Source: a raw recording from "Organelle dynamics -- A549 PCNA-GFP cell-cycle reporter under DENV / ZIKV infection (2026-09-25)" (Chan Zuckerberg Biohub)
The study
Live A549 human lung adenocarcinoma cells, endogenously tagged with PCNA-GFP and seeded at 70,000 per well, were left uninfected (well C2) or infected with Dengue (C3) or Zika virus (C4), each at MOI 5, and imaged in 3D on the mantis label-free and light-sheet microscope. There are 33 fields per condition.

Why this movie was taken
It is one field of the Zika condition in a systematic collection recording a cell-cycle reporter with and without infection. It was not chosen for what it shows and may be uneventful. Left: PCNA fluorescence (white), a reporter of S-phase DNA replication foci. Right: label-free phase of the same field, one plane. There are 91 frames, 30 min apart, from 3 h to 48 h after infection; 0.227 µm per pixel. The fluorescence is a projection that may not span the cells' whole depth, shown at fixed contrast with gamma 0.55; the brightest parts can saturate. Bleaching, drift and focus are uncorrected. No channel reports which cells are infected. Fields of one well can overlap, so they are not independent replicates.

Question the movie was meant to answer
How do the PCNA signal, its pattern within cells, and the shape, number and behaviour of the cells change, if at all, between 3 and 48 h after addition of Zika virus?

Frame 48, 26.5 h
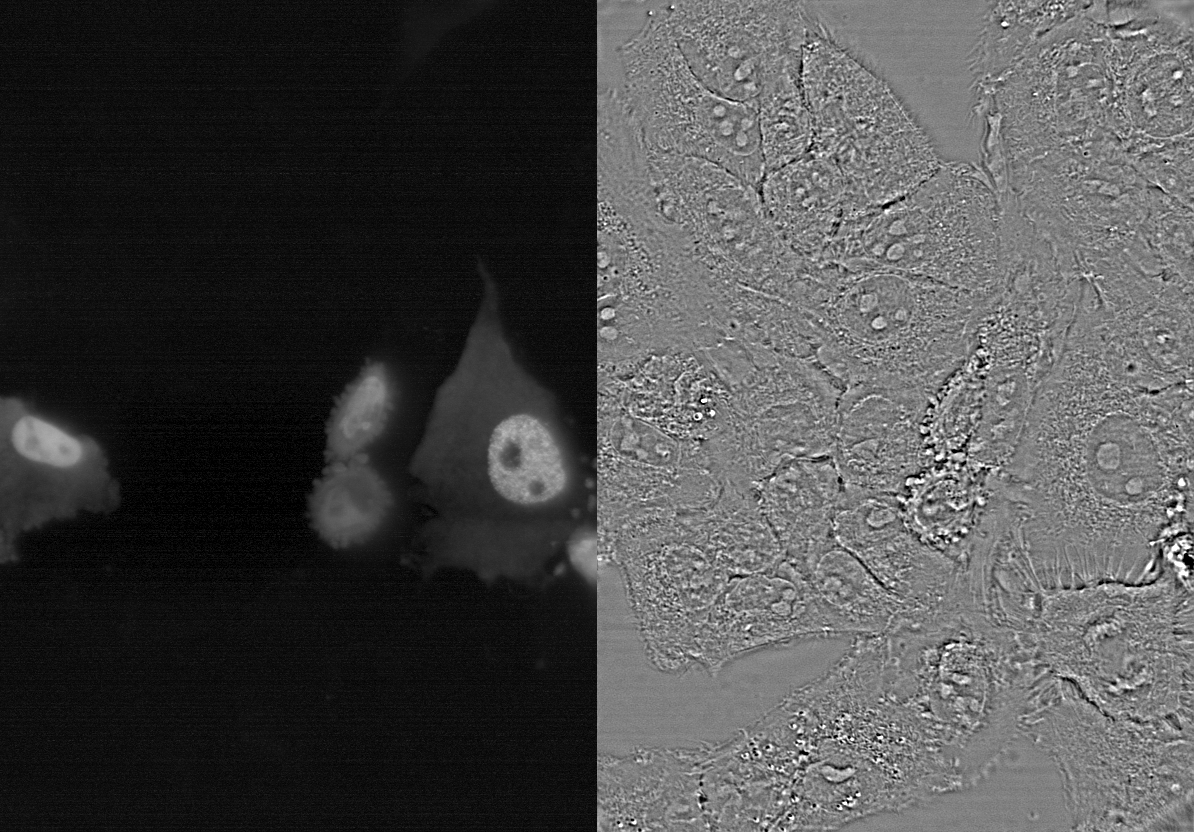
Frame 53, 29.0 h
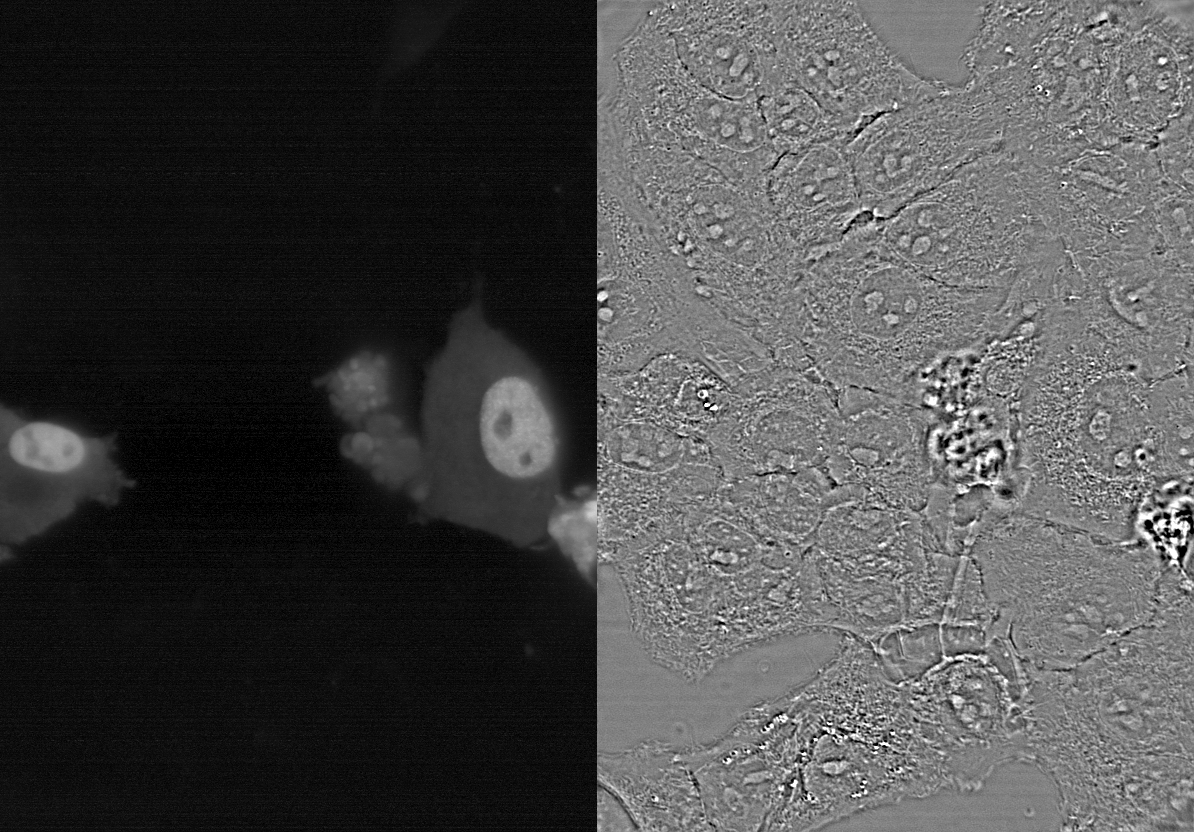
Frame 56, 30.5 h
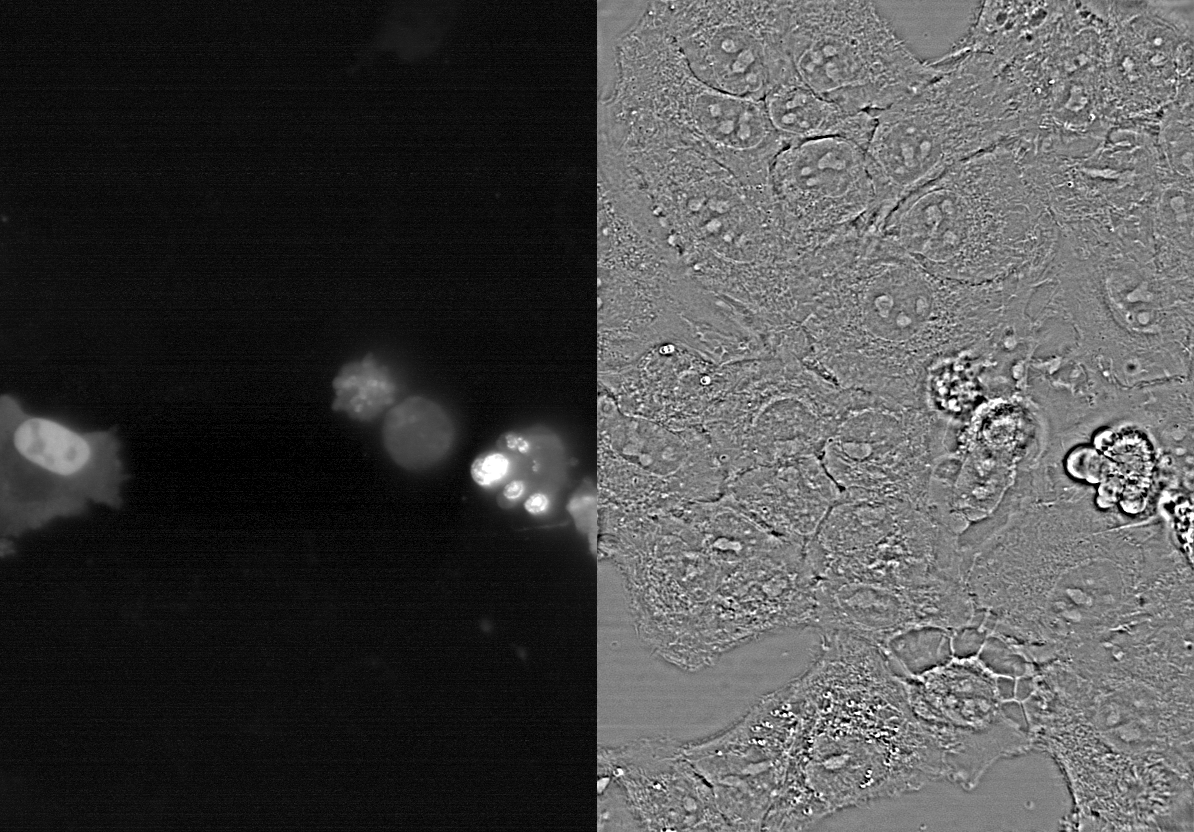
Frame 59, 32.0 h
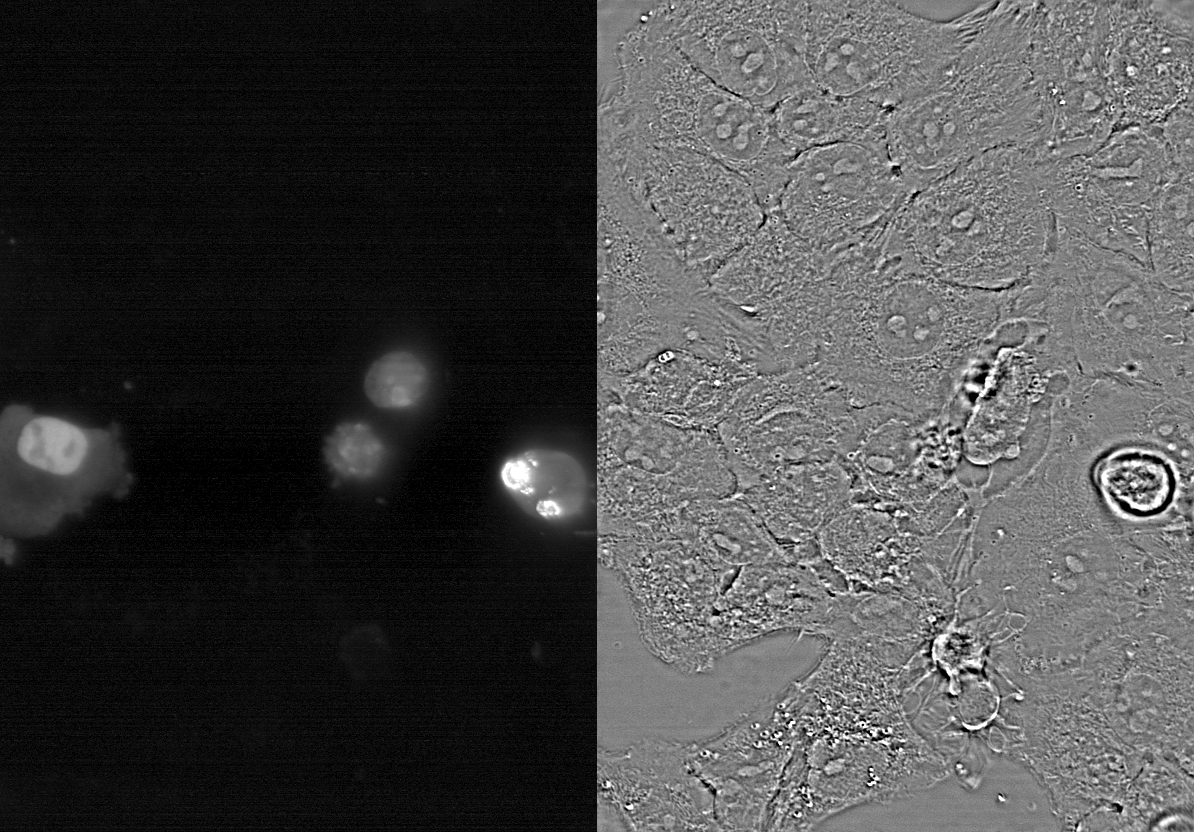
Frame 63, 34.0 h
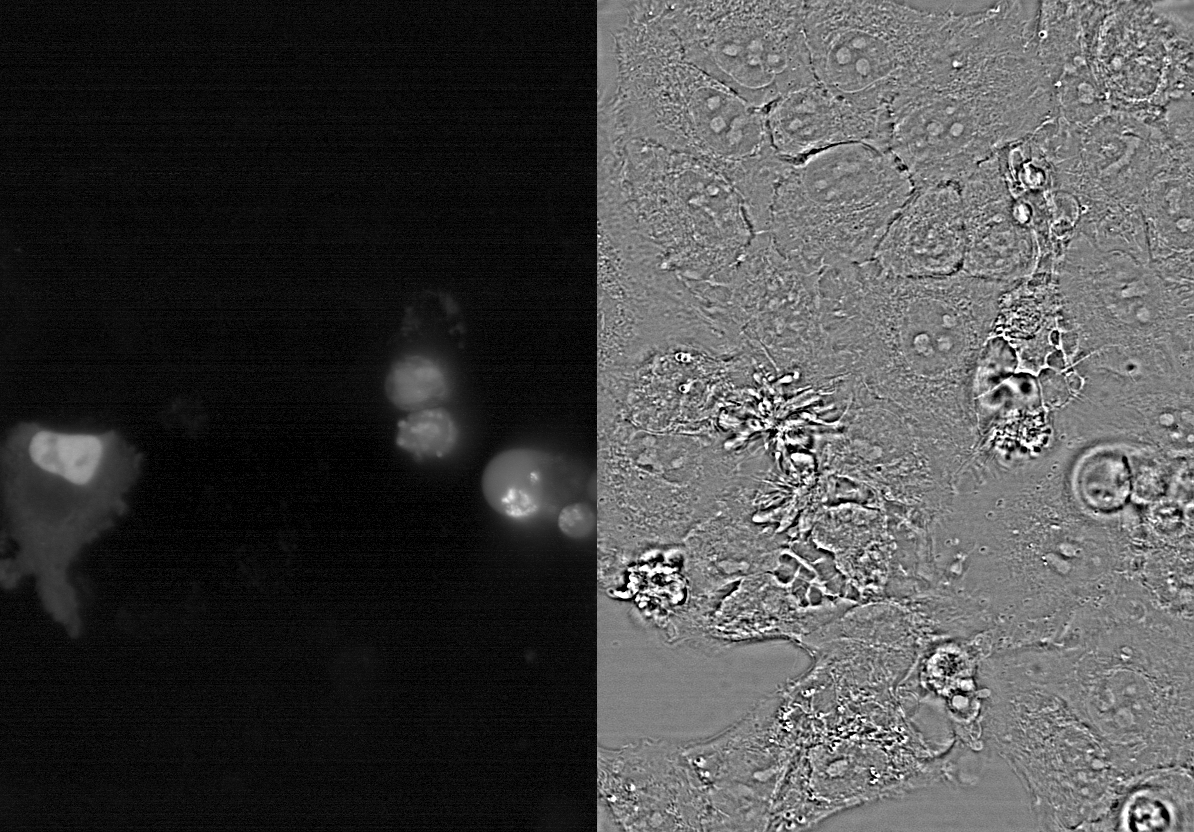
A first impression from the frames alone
Replication foci fade in one cell as the neighbours it borders collapse. The late daughters collapse into lobes at 28.0 h. The field-edge cell borders them and loses most of its S-phase PCNA foci in the same interval, then collapses by 30.5 h. The notes treat these as separate events. The shared timing and closeness suggest a local signal from dying cells, or a local pulse of virus or damage, that stops replication before killing the neighbour. A common cause or coincidence is equally possible, and slight defocus could smooth the foci. This is one case.

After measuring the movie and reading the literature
DNA-copying spots vanish before a cell dies
In a dish given Zika virus, one cell lost the spots that mark DNA copying just as its neighbours fell apart and died 2.5 hours later, but another cell did much the same with no dying neighbour in view and two cells touched by dead ones finished copying normally, so a signal from the neighbours is unproven and unlikely.

A cell at the field edge of a Zika-exposed well starts copying its DNA at 24.0 h, when smooth PCNA breaks into replication foci. The first reader saw the foci fade as two neighbouring daughters fell apart, and proposed a local signal. The fade is real in this one nucleus; the signal is not supported.

What could not be tested comes first: the raw depth stacks, infection status, DNA synthesis itself, and enough S-phase cells near and far from deaths. Cause is therefore open.

Foci contrast peaks at 24.5 h (0.119 against 0.03 before S phase), settles near 0.08, then drops in one frame to 0.049 at 28.0 h and stays there until the cell collapses at 30.5 h. The early dip also occurs in control nuclei, so the abnormal event is the 28.0 h step, and it does share its frame with the daughters' collapse. Intensity is steady. Blur strong enough to mimic the step would soften the nuclear edge three times more than seen, though a projection of limited depth could still hide foci. Another dying cell had been alongside for two hours or more while foci were bright.

The best comparison is in another Zika field. A nucleus there starts S phase at 10.5 h, loses its foci by 13.5 h and collapses at 15.0 h, with no neighbour in view collapsing beside it. In a third field a nucleus goes smooth by 23.0 h with no corpse touching it, and survives. Two of two nuclei touched by fresh corpses keep their foci and finish S phase, though both were further into S phase. So a dying neighbour was not needed in the other clear cases, and did not suffice in these two. One lobed nucleus kept foci for about 10 h and seems to have died without a long smooth stage, at coarse sampling.

Counting S phases with visible onset and end, 3 of 8 in Zika fields clearly stop without the late pattern, 5 of 8 with doubtful ones; 0 of 5 do so in one uninfected field (0 of 8 with an inferred second one), where S phase lasts 13.5-17.5 h (corrected by). One well per condition makes this only suggestive.

The nearest known result is that the integrated stress response stops replication forks within an hour by cutting histone supply; Zika is reported to activate that pathway in A549 (search opening). The record reports no such result. What is left as new is a live time course of foci loss before death in two cells, and a hint, not proof, of early S-phase stopping in some Zika-exposed cells.

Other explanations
1. Signal, virus pulse or damage from the collapsing daughters (about 12%). For: step and collapse share frame 51; debris touches the cell. Against: C4_0253 #1 does it without a dying neighbour in view; 2 of 2 corpse-touched nuclei finish S phase, though these were in later S.
2. The other dying cell at the right edge as trigger (about 5%). For: closest, present from about 24.5-26 h. Against: foci stayed for two hours or more beside it; same counter-tests.
3. Common cause, neighbours failing together from similar infection timing (about 10%). For: many deaths after 28 h in this field. Against: C4_0253 event is at 13.5 h. Not separable from the best explanation without an infection marker.
4. Defocus, nuclear flattening or limited projection depth (about 5% as sole cause). For: nucleus enlarges; sharpness dips 6%. Against: blur simulation; lasts five frames.
5. Normal S-phase exit (about 1%). Against: 3.5 h against 13.5-17.5 h in controls, no late-S foci.
6. Phototoxicity or reporter stress (about 2%). For: cannot be excluded cell by cell. Against: not seen in controls under the same imaging.

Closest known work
- NEAREST, PMC7366693 (opened at passages): the integrated stress response, triggered by drugs in U2OS, cuts fork progression and EdU incorporation within 1 h through loss of histone supply; virus infection is named as a natural trigger. Same: fast cell-intrinsic stop of replication under stress. Differs, and left as new here: a live PCNA time course in Zika-exposed wells, with own death 1.5-2.5 h after foci loss in two cells.
- PMC8265652 (search opening only): Zika in A549 gives sustained PERK activation and eIF2alpha phosphorylation. Same cells and virus. Differs: no S-phase imaging in the part seen.
- PMC3447815 (opened at passages): live endogenous PCNA, early/mid/late patterns, about 8 h S phase; hydroxyurea holds early-type small foci for 16-20 h. Same readout. Differs: foci persist there, vanish here.
- PMC9093132 (opened at passages): Zika in neural progenitors; DNA damage, no Chk1/Chk2 activation, mitotic catastrophe. Differs: death through mitosis, no PCNA foci.
- PMC7349056 (opened at passages): Zika in A549; apoptosis mainly without RIG-I at low dose. Differs: no cell-cycle readout.
- PMC5133962 (search opening only): Zika, p53 and genotoxic stress in neural progenitors.

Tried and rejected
- Early segmentation was unreliable while the nucleus was cut by the field edge (before frame 34); not used. One multi-movie run failed and was rewritten.
- Tracking first gave 4 of 5 Zika S phases as premature. This overcounts: broken tracks dropped normal S phases visible in checks. Corrected to 3 clear, or 5 with doubtful ones, of 8.
- 'Half the fade preceded the collapse' withdrawn as an argument: control nuclei show the same early dip.
- Daughter texture and phase high-frequency power as focus references: no frame-51 change, but weak proxies.
- other8 #14 (faint, median 0.067) not counted as an S phase.
- Dengue and C4_0264 not opened (five openings used).

